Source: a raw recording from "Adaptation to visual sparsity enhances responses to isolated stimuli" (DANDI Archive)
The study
The authors image genetically targeted neurons of the motion-vision pathways in the optic lobe of living, head-fixed Drosophila viewing light and dark patterns. They ask how these cells adapt to stimulus sparsity, that is, whether contrast changes are rare and isolated or dense.

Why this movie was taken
It is one of many recordings collected across cell types of the ON (brightening) and OFF (darkening) pathways; it was not chosen for what it shows. It films Mi1 neurons, ON-pathway medulla cells, expressing GCaMP6f (brighter = more calcium; listed genotype +;UASGC6f;R19F01) in a 2-7-day-old female. The optic lobe is built of repeating columns serving neighbouring points of the visual field. Top: fluorescence. Bottom: difference from each pixel's median in this clip (grey none, white brighter, black dimmer). One plane; 195 frames, each averaging 4 raw frames, about 0.31 s apart, assuming 13 frames/s (the file also carries a conflicting rate of 3). The clip covers one minute, starting 3.0 min into a 6 min recording. Stimuli and their times are not recorded; the scale is unknown and orientation may be rotated or mirrored. Speckle is photon noise; paired black and white edges may be tissue motion, and faint stripes stray stimulus light. No motion or bleaching was corrected for this clip beyond the authors' alignment.

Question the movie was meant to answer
Does calcium in Mi1 neurons change during visual stimulation, and if so where, when and in which direction?

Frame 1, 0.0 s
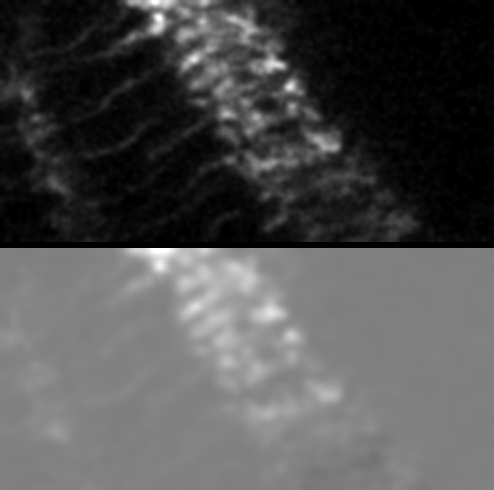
Mi1 neurons are the ON-pathway relays of the medulla, roughly one per column. In other work, photoreceptors hyperpolarise L1 when light brightens. This relieves glutamatergic inhibition of Mi1 through GluClα, so Mi1 depolarises in a graded way, calcium enters, and acetylcholine is released onto the direction-selective T4 cells in layer M10. L1 is not the whole story: Mi1 resists cell-specific loss of GluClα, and the GABA receptor Rdl also contributes (PMC6845231). Each Mi1 arborises in M1, M5 and M9-10. Here the broad band, with a patchy outer row and an inner row of elongated arbors, is probably M1 through M5. Thin parallel axons run from it to a fainter band, probably the M9-10 terminals. No cell bodies are evident in this plane.

The experiment asks whether GCaMP6f calcium in these columns follows contrast, and how sparse or dense stimulation reshapes that response.

Mi1 cells are already in a raised calcium state: many neighbouring columns sit about 45-100% above their clip median in both outer and inner arbors, most strongly at the upper end of the band. The axons and terminal band add little light, but relative to their dim baseline they are raised by roughly 40-90%, consistent with activity carried along the whole neuron. Columns at the lower end are near or slightly below median, so the elevation is not uniform. A recent brightening could explain this, as could slow drift in baseline or focus; one frame cannot separate them.

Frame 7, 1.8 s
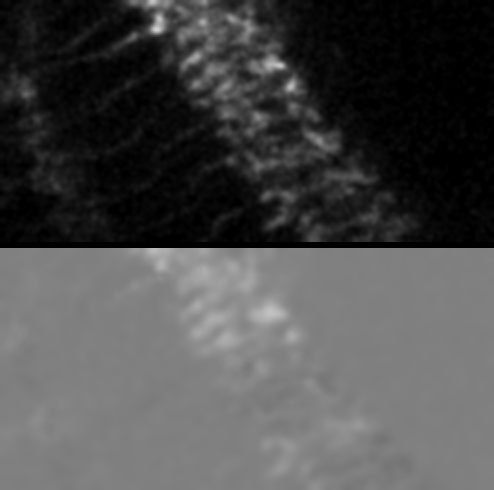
Mi1 columns are now changing calcium on separate schedules, as expected if each follows light at its own point in visual space. Between 0.3 and 0.9 s the lower-middle column falls from about 50% above its clip median to just below it, in both outer and inner arbors, while upper columns hold or gain calcium. It partly recovers by 1.2-1.5 s, then slips again. By 1.8 s the upper columns have dropped clearly but remain above median. At the lower end, the dim inner arbors have risen slightly to median, while the lowest outer arbors have sunk about a quarter below theirs.

The arbors keep their positions while neighbouring groups move in opposite directions early in this interval, so whole-field drift or focus change is a poor sole explanation. The later fall is shared by most of the band and could include one. Probably local darkening restores L1 glutamate release, which closes Mi1 down, while brightening elsewhere relieves it. The falls take only a few frames, compatible with GCaMP6f decay. Axons and M9-10 terminals also dim, suggesting that the fall reaches the output end, where transmitter release onto T4 would presumably drop.

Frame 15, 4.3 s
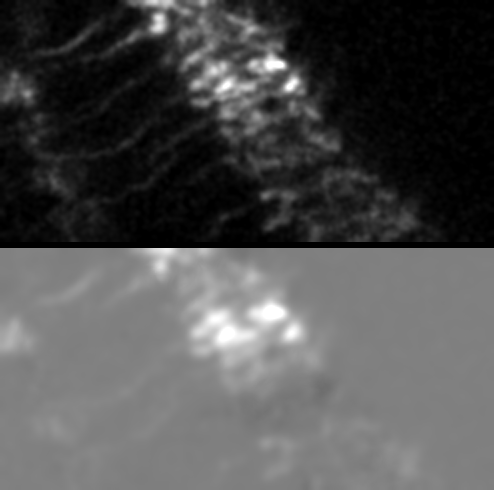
A small group of neighbouring Mi1 columns in the upper-middle band has now switched from falling to strongly rising calcium. Mid-band columns first sink below their median, most clearly at 2.5-3.1 s, while the upper columns lose most of their elevation. Recovery begins by 3.4 s. By 4.0 s this group climbs steeply, and by 4.3 s it is about three times its median, exceeding its earlier level.

The outer and inner arbors rise together, as expected if whole columns depolarise. The adjoining mid-band columns rise only about a third as much, and the lower-middle column stays slightly below median, so the drive is local: probably a light patch reaching a few points in visual space, relieving L1 inhibition there. Rebound after darkening could add to it.

Axons and terminals at the upper end brighten earlier, from about 2.8-3.1 s, so they probably belong to other columns near the frame edge, whose arbors rise with them; a slight tissue shift may contribute. Axons that plausibly serve the active group strengthen only modestly from 3.4 s, so calcium at their output end appears to rise less.

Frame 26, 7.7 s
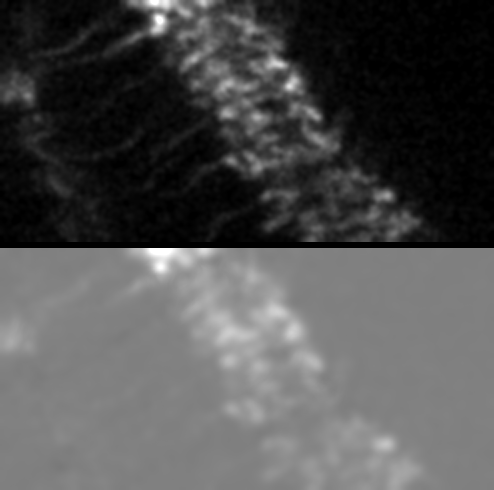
Calcium elevation in Mi1 is now shared among many more columns instead of concentrated in one group. The upper-middle columns stay high for about three seconds, dipping at 5.5-5.8 s and recovering by 6.5 s, then lose much of their excess by 7.7 s, though they still sit at about twice their median. Mid-band columns below them fluctuate, with an early outer-arbor peak at 4.9 s, then both their rows roughly double by 7.1 s, when the lower-middle column joins. The lowest columns, mixed around median at 4.9 s, reach a modest absolute elevation by 6.2 s and, after easing at 7.1 s, rise again.

Each group follows its own sequence of ups and downs, so these columns are probably tracking repeated local luminance changes. The long plateau could reflect maintained light or closely spaced brightenings whose calcium signals merge in GCaMP6f; without stimulus times, this cannot be called adaptation.

Mid-band and lower-middle axons brighten with their arbors at 7.1 s, by about 90-100%, and lower M9-10 terminals by nearly half, so the response probably reaches the outputs. By 7.7 s these have fallen back toward median ahead of the arbors, although a small focus shift could also dim such thin processes. The upper-edge axons and their terminal patch remain well above median.

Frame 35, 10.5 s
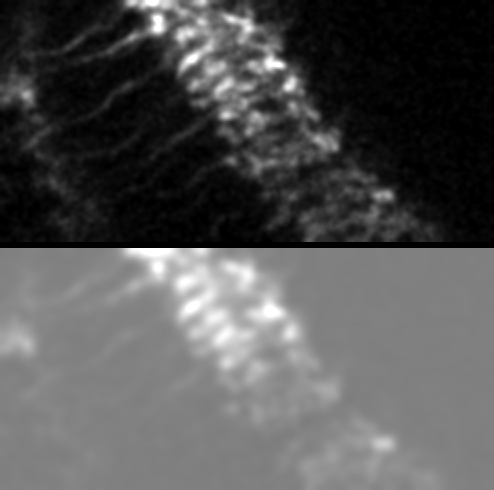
Mi1 activity is separating again along the band: the upper columns climb to their strongest calcium yet and the upper-middle ones rise again, short of their earlier plateau, while columns in the lower-middle band close down and then recover. The lower-middle group loses its elevation by 8.0 s and dips below median at 8.3-8.6 s, most clearly in its outer arbor, just as the upper columns begin their rise. It is back modestly above median by 9.8 s. The lowest columns also lose part of their excess by 9.2 s, then their outer arbors brighten again.

The upper rise is steep to 9.2 s, briefly eased at 9.8 s, then renewed in outer and inner arbors alike, while the upper-middle columns climb more continuously to 10.5 s. Successive local brightenings arriving before GCaMP6f decays would probably produce this summation, with local darkening silencing the neighbours; lateral inhibition could contribute.

An axon leaving the upper-middle group is now traceable to the terminal band and above median, supporting calcium reaching the output end, although a small focus shift could also reveal it.

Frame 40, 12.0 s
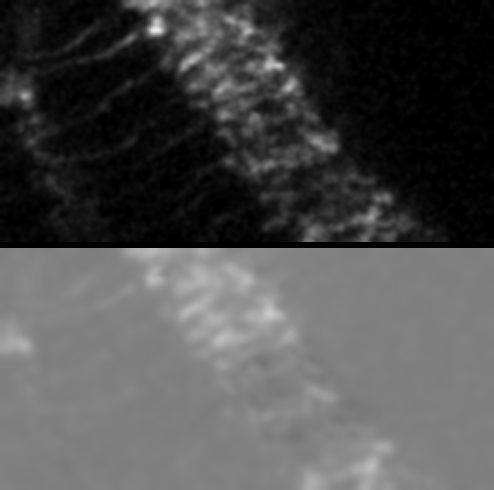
Raised calcium in Mi1 now passes to columns farther down the band as the strong upper response decays. Upper and upper-middle columns lose much of their excess between 10.5 and 11.1 s, then decline more slowly, still above median at 12.0 s. Meanwhile the lower-middle group, which had only just recovered, climbs in outer and inner arbors to about twice its median near 11.4 s, as mid-band columns peak with it. Between 11.7 and 12.0 s it drops sharply, along with mid-band columns that fall to about median, just as the lowest columns brighten.

Separate local brightenings, or a light edge crossing neighbouring points, could produce this order; one sequence cannot distinguish them. The early upper fall probably combines the end of ON drive with GCaMP6f decay. The abrupt mid-band fall suggests darkening and renewed L1 inhibition, though fine dark edges at 12.0 s suggest that a slight tissue shift contributes.

The lower-middle column's axon brightens with the 11.4 s peak, by about 70%, and the middle and lower M9-10 terminals rise by about 40% in the same frame, so calcium probably reaches outputs there. The upper M9-10 terminal patch stays raised throughout.

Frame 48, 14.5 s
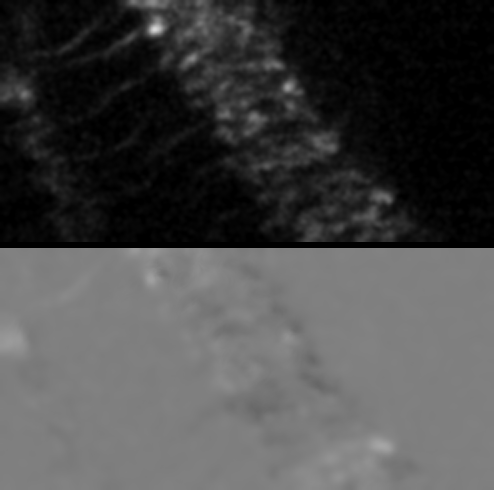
Mi1 columns go from a sharply local calcium rise to near-median levels across most of the band. By 12.9 s an upper-middle group surges in outer and inner arbors, while the columns above it fade toward median and the lower-middle ones dip below it; the lowest columns also peak. The lower-middle column then reverses, its outer arbor and elongated inner arbor rising together by 13.5 s. That pairing, set off from its neighbours by dimmer tissue, supports the column as the unit of response.

Between 13.5 and 14.5 s these groups fall together, unlike their earlier staggered changes. Widespread darkening or loss of ON drive, followed by GCaMP6f decay, would probably explain this. Dark edges along the outer arbors suggest that a small tissue shift exaggerates it.

A mid-band axon strengthens faintly during the surge, with weak terminal brightening at 13.5 s. The upper M9-10 patch remains raised at 14.5 s, so the output ends do not all fall with the arbors.

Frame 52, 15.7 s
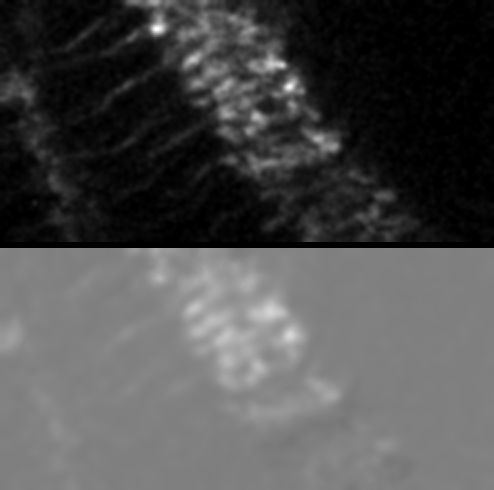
A broad block of Mi1 columns switches back on, starting in the upper-middle group and then extending to its neighbours on both sides. That group begins to rise by 15.1 s, in outer and inner arbors together, and climbs steeply to about twice its median at 15.7 s. The lower-middle column does the opposite at first: its calcium sinks to less than half its median at 14.8-15.1 s, starts back at 15.4 s, then jumps above median by 15.7 s as the upper columns also rise. The lowest columns stay dim.

Opposite changes across a sharp columnar border argue against tissue shift as the main cause. Probably light reaches the upper-middle points first while the lower-middle point is still dark, then brightens it too, lifting L1 inhibition; rebound from the dip could add to that rise.

Several axons strengthen, and the axon of the lower-middle column falls and recovers with its own arbors while a neighbouring axon rises. Mid-band M9-10 terminals gain a little by 15.4-15.7 s. This opposite movement of neighbouring axons is good evidence that each carries its own column's activity toward the outputs.

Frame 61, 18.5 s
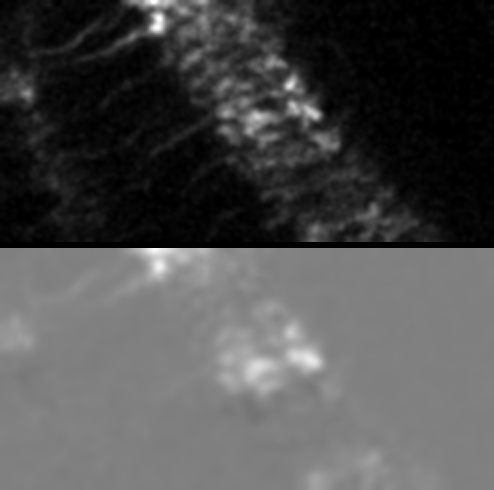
Mi1 calcium splits into separate foci after the broad response collapses. The lower-middle column peaks last, at 16.0 s, when the upper columns are already fading; by 16.6 s it is slightly below median and the block above keeps only a weak excess. That block recovers at 17.2 s and eases at 17.5 s. The mid-band group at its lower border then surges in outer and inner arbors by 17.8 s and remains high at 18.5 s as the columns above fall nearly to median. The lower-middle column never rejoins, while the lowest columns rise modestly.

These sharp borders again favour independent local luminance signals. Probably light persists or returns at the mid-band points while ON drive ends above; slow GCaMP6f decay could prolong the plateau.

Arbors at the upper frame edge also surge by 18.5 s, and the axons leaving them brighten with them. This strengthens the earlier inference that edge columns drive those axons, though their link to the raised M9-10 patch is not traceable.

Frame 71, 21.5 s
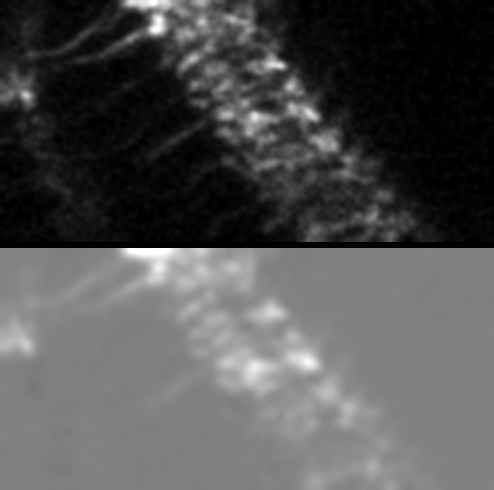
Mi1 calcium spreads from isolated foci to almost the whole band, this time by gradual recruitment, not one synchronous jump. The mid-band group eases by 19.1 s, recovers by 20.0 s and stays high, while the columns above it, nearly at median before, climb from 19.4 s in outer and inner arbors. The lower-middle columns, left out of the last surge, now rise too, first and most clearly in their outer arbors from 19.1-19.4 s, with inner arbors weaker. The lowest columns peak at 20.0-20.6 s, then ease.

Probably successive brightenings reach more points in visual space, and GCaMP6f decay lets their signals overlap; a wider light area could do the same. Slow focus drift could add to the shared rise, but the separate dips argue against it alone.

The upper-edge arbors, their axons and the upper M9-10 patch strengthen together, supporting calcium reaching output ends there. A mid-band axon also brightens by 21.5 s, yet lower terminals stay near median.

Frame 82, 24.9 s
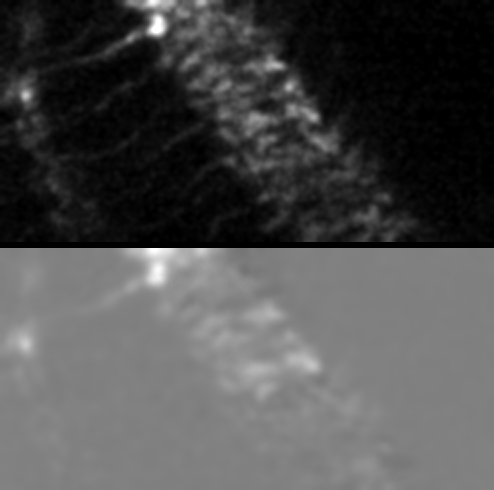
Mi1 columns build a second, stronger shared calcium response, then lose most of it within about 0.6 s. The broad elevation first eases at 22.2 s. The mid-band group rebounds alone by 22.8 s, in outer and inner arbors, while inner arbors just below it sink below median. By 23.4 s the whole block above joins in, and it peaks near 24.3 s, when the dipped arbors rise briefly to about half above median.

Light probably returns to the mid-band points before the upper ones, with renewed L1 inhibition next door; lateral inhibition could sharpen that border. The joint fall by 24.9 s suggests widespread loss of ON drive, with the mid-band group keeping the most calcium. A small focus shift could exaggerate so shared a fall.

Mid-band axons strengthen from 23.4 s and lower M9-10 terminals rise faintly, consistent with calcium reaching outputs. Most axons then lose their excess with the arbors, whereas one upper-edge axon and the upper terminal patch remain at about twice their median after the arbors fall.

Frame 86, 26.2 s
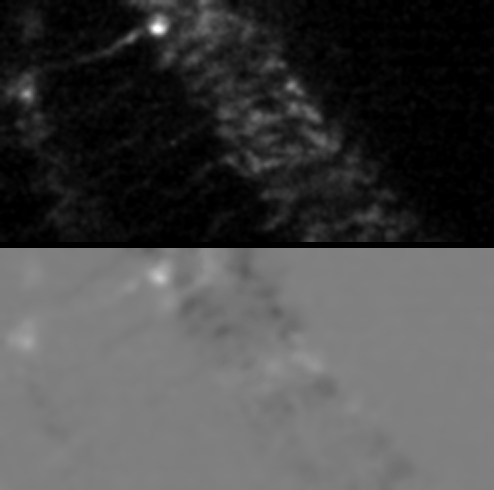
Mi1 columns now switch off in sequence, ending in a low-calcium state across most of the band. The upper columns give up their excess by 25.2 s and sink below median by 26.2 s in both outer and inner arbors. The mid-band group instead holds its calcium through 25.5 s, as inner arbors farther down rise slightly, then fades at 25.8 s and drops steeply by 26.2 s. The earlier reading of a joint loss of ON drive was therefore too broad: light probably stays on or returns at the mid-band points after darkening restores L1 inhibition above. The last drop is widespread and mid-band axons dim with it, so a slight focus shift may exaggerate it.

At the upper edge, arbors lose their surge, but a rounded swelling, its axon and the M9-10 patch stay raised and decline more slowly together. This supports one neuron linking them, with its output-end calcium outlasting the fall in neighbouring arbors. Lower terminals dip slightly below median.

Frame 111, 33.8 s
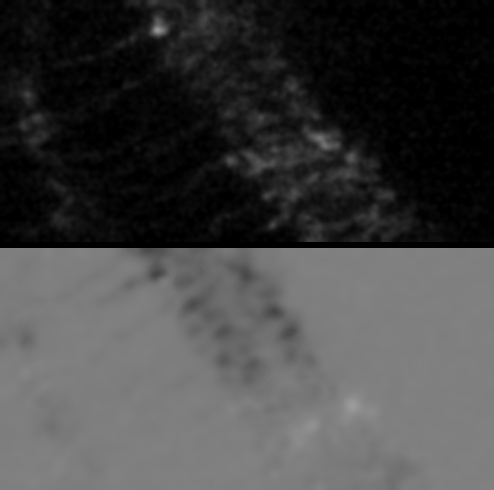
Mi1 columns in the upper band settle into a prolonged low-calcium state, while a single focus reactivates lower down. The upper arbors stay below median throughout. The mid-band group holds near median until 28.9 s, then drops by about a third within one frame, as do most arbors and axons, and remains low. Probably these points stay dark or lack brightening, so L1 inhibition persists; so sudden a fall across the field could be shared darkening or a small focus shift, and slow drift or bleaching could deepen the long decline.

The lower-middle column recovers from 31.4 s and by 32.0 s is about a third above median in outer and inner arbors together, against dim neighbours above. It stays raised until 33.5 s. Its axon strengthens with it, by about three-quarters at 32.0 s, and small M9-10 patches rise weakly after that, so activity probably reaches the outputs. By 33.8 s it has faded below median and an outer arbor just below it is raised, as expected for a light edge crossing neighbouring points or two separate brightenings.

The upper-edge swelling, its axon and the M9-10 patch finally fall below median, the patch losing its excess before the swelling. They may still be one neuron, but calcium does not last longest at its output end.

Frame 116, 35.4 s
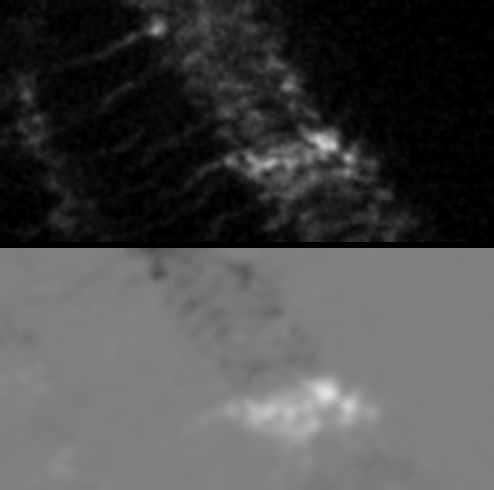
The lower-middle Mi1 column fires up again, in two pulses about a second apart, and ends far above the quiet columns above it. Its outer and inner arbors surge together by 34.5 s, lose much of that excess by 34.8 s, then climb in two steps to about twice their median at 35.4 s. The arbors of the next column down follow the same two pulses without returning to median between them, its outer arbor more than doubling. The lowest columns brighten only briefly, at 34.2-34.5 s.

Light probably returns twice to the same few points in visual space, each time relieving L1 inhibition, with residual GCaMP6f signal adding to the second rise. The return weakens a simple single-edge explanation for the earlier handover. The upper columns' deficit also shrinks, deepens and shrinks again in step, so a small focus shift may exaggerate the dip, but cannot explain so local a surge.

The column's axon strengthens with the pulses by about 80-95%, nearly as much as the arbors, while M9-10 patches rise only faintly, so calcium probably reaches the outputs with a smaller increase.

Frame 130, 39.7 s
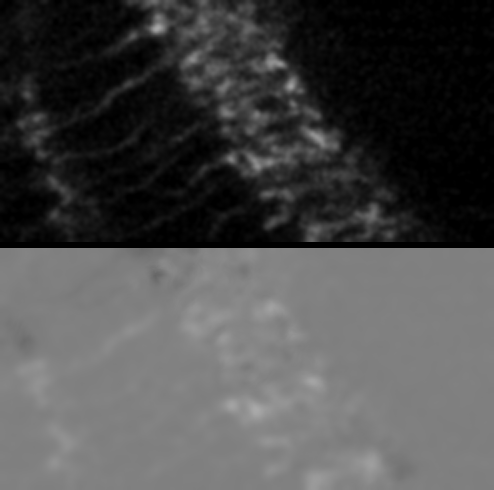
Upper and middle Mi1 columns leave their long low-calcium state, while the lower-middle column stops being the lone focus. Its surge decays quickly, nearly all of the excess gone by 36.3 s, then returns from 37.8 s to a peak at 38.5 s about as strong as the last one, with outer and inner arbors roughly doubled. The upper columns climb back to about median at the same moment. By 39.1 s the lower-middle column is close to median and the upper columns lie well below theirs. Within about 0.6 s those columns swing above median, with the lowest inner arbors also rising and the lower-middle column pulsing again more weakly.

Probably light reaches the lower-middle point again, then many points in visual space, relieving L1 inhibition broadly; rebound from the preceding dip could add to the later rise. This reversal makes bleaching a poor main explanation for the long decline.

The axons of the lower-middle and upper groups and several M9-10 patches brighten, dim and rebound with the arbors, consistent with calcium reaching the outputs. However, the upper group's axon and nearby terminals were already raised from 37.2 s while their arbors remained low, and thin processes look unusually distinct, so a small focus shift probably contributes.

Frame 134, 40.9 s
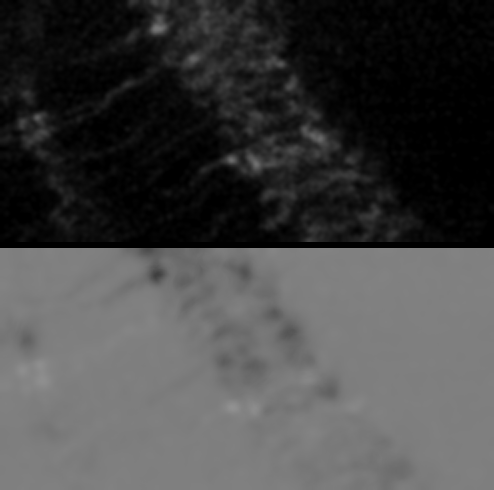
Mi1 columns lose their brief shared activation within about 1.2 s, the borders of the response shrinking toward the lower-middle column. Calcium falls steeply in the upper, upper-middle and lowest columns by 40.0 s. By 40.3 s the mid-band arbors just above the lower-middle column are already below median, while that column, declining steadily itself, is still slightly raised, mainly in its inner arbor. A small inner-arbor excess remains visible at 40.9 s as its outer arbor and the upper columns sink further below median.

Probably darkening, or the end of a brief brightening, restores L1 inhibition at most points, while the lower-middle column takes longer to reach median because it started higher or because ON drive lasts longer there. The speed fits GCaMP6f decay. The last drop dims nearly everything, and paired light and dark edges flank the column's outer arbor, so a small tissue or focus shift probably deepens it.

The upper group's axon and its likely M9-10 patch hold their excess through 40.3 s, after the arbors have begun to fall, and both are still raised by about a quarter at 40.9 s. Calcium may clear more slowly at these outputs, though cells partly outside the plane could also supply them.

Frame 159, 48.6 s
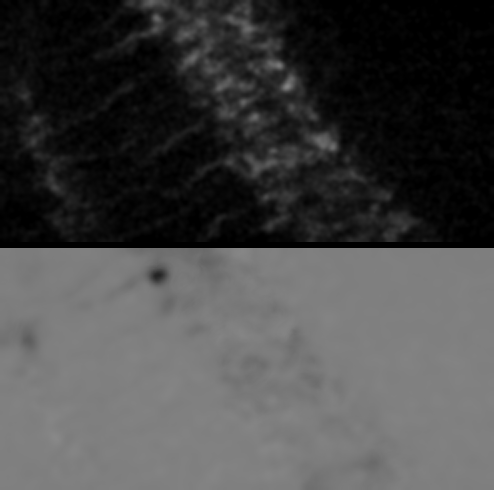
Mi1 columns in the lower half of the band fire a shared pulse and a weaker echo, then fall quiet as the low-calcium state spreads down to them. By 43.4 s the lower-middle column surges in outer and inner arbors, and the lowest inner arbors rise with it, while the upper columns recover only to about median. Axons and M9-10 patches brighten too, so calcium probably reaches the outputs. The pulse is gone by 44.0 s, and a smaller, briefer one follows at 45.2 s, shared by several arbors and axons. The lower-middle column then sinks well below median at 46.2-48.3 s, interrupted by a partial return near 47 s, with its lowest neighbours slightly raised at first. Local darkening with renewed L1 inhibition probably outlasts simple GCaMP6f decay.

By 48.6 s most columns climb back toward median without exceeding it, perhaps the start of renewed ON drive. The set of sharp axons has changed and the tissue has moved slightly since about 45.5 s, so a change of imaging plane may contribute to this low state.

The upper-edge swelling, its axon and the M9-10 patch stay low through this recovery. Their shared deficit again suggests one neuron, either persistently less active or partly out of plane.

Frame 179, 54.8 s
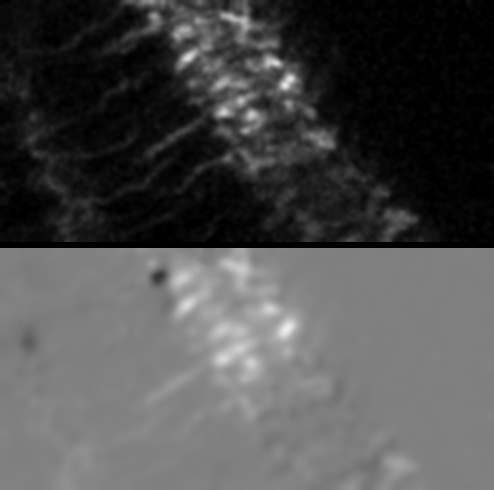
Upper and mid-band Mi1 columns break out of their long low-calcium state with a strong shared surge, after two more restricted attempts. The lowest outer arbors rise first, to about two-thirds above median at 52.0 s. The upper columns follow at 52.9 s, by about half in inner and three-quarters in outer arbors, with mid-band columns hardly included, but nearly the whole band is below median at 53.8 s. Within the next second, outer and inner arbors of the upper through mid-band columns brighten together, the upper-middle ones approaching twice their median. The lower-middle column barely joins, although the lowest outer arbors rise.

Probably light returns to many upper and mid-band points at once, relieving L1 inhibition; rebound from the dip could add. The weak rise near 49.5 s is less certain, because paired edges suggest tissue shift.

A mid-band axon triples at the surge, a larger proportional rise than in its arbors, and lower M9-10 terminals brighten faintly, so calcium probably reaches the outputs. Sharper axons suggest that focus contributes too.

The upper-edge swelling and M9-10 patch stay low beside surging arbors. Their persistent shared deficit further supports one neuron, undriven or locally out of plane.

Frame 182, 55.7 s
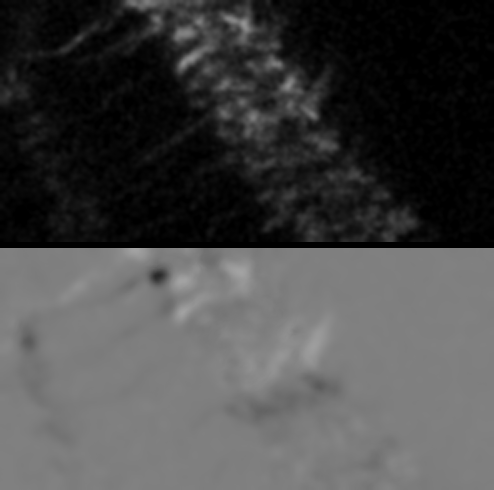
Mi1 columns lose the shared surge within about 0.6 s, although a shift of the imaging plane is probably mixed in. The upper through mid-band arbors stay bright at 55.1 s, while the lower-middle column already slips below median. By 55.4 s the surge falls steeply in outer and inner arbors, and by 55.7 s only upper and mid-band columns keep a small excess. Darkening or the end of ON drive, restoring L1 inhibition, would fit this fall at GCaMP6f's decay speed.

However, the axons on either side of the mid-band and the middle terminals drop to about half their median, as the bright mid-band axon returns to its own. Meanwhile a thin oblique process, possibly a neurite leading toward a cell body, brightens beyond the outer arbors. It starts to appear during the surge at 54.8 s and is clearest at 55.4-55.7 s, so slower calcium entry into that neurite is possible. Yet so deep an axonal loss beside other processes that gain is not readily explained by a calcium fall alone, so the loss is probably exaggerated.

An upper-edge axon brightens, while a separate below-median axon now runs from the dark swelling toward the M9-10 patch. This strengthens their anatomical link, but the plane shift makes silence in that neuron less certain.

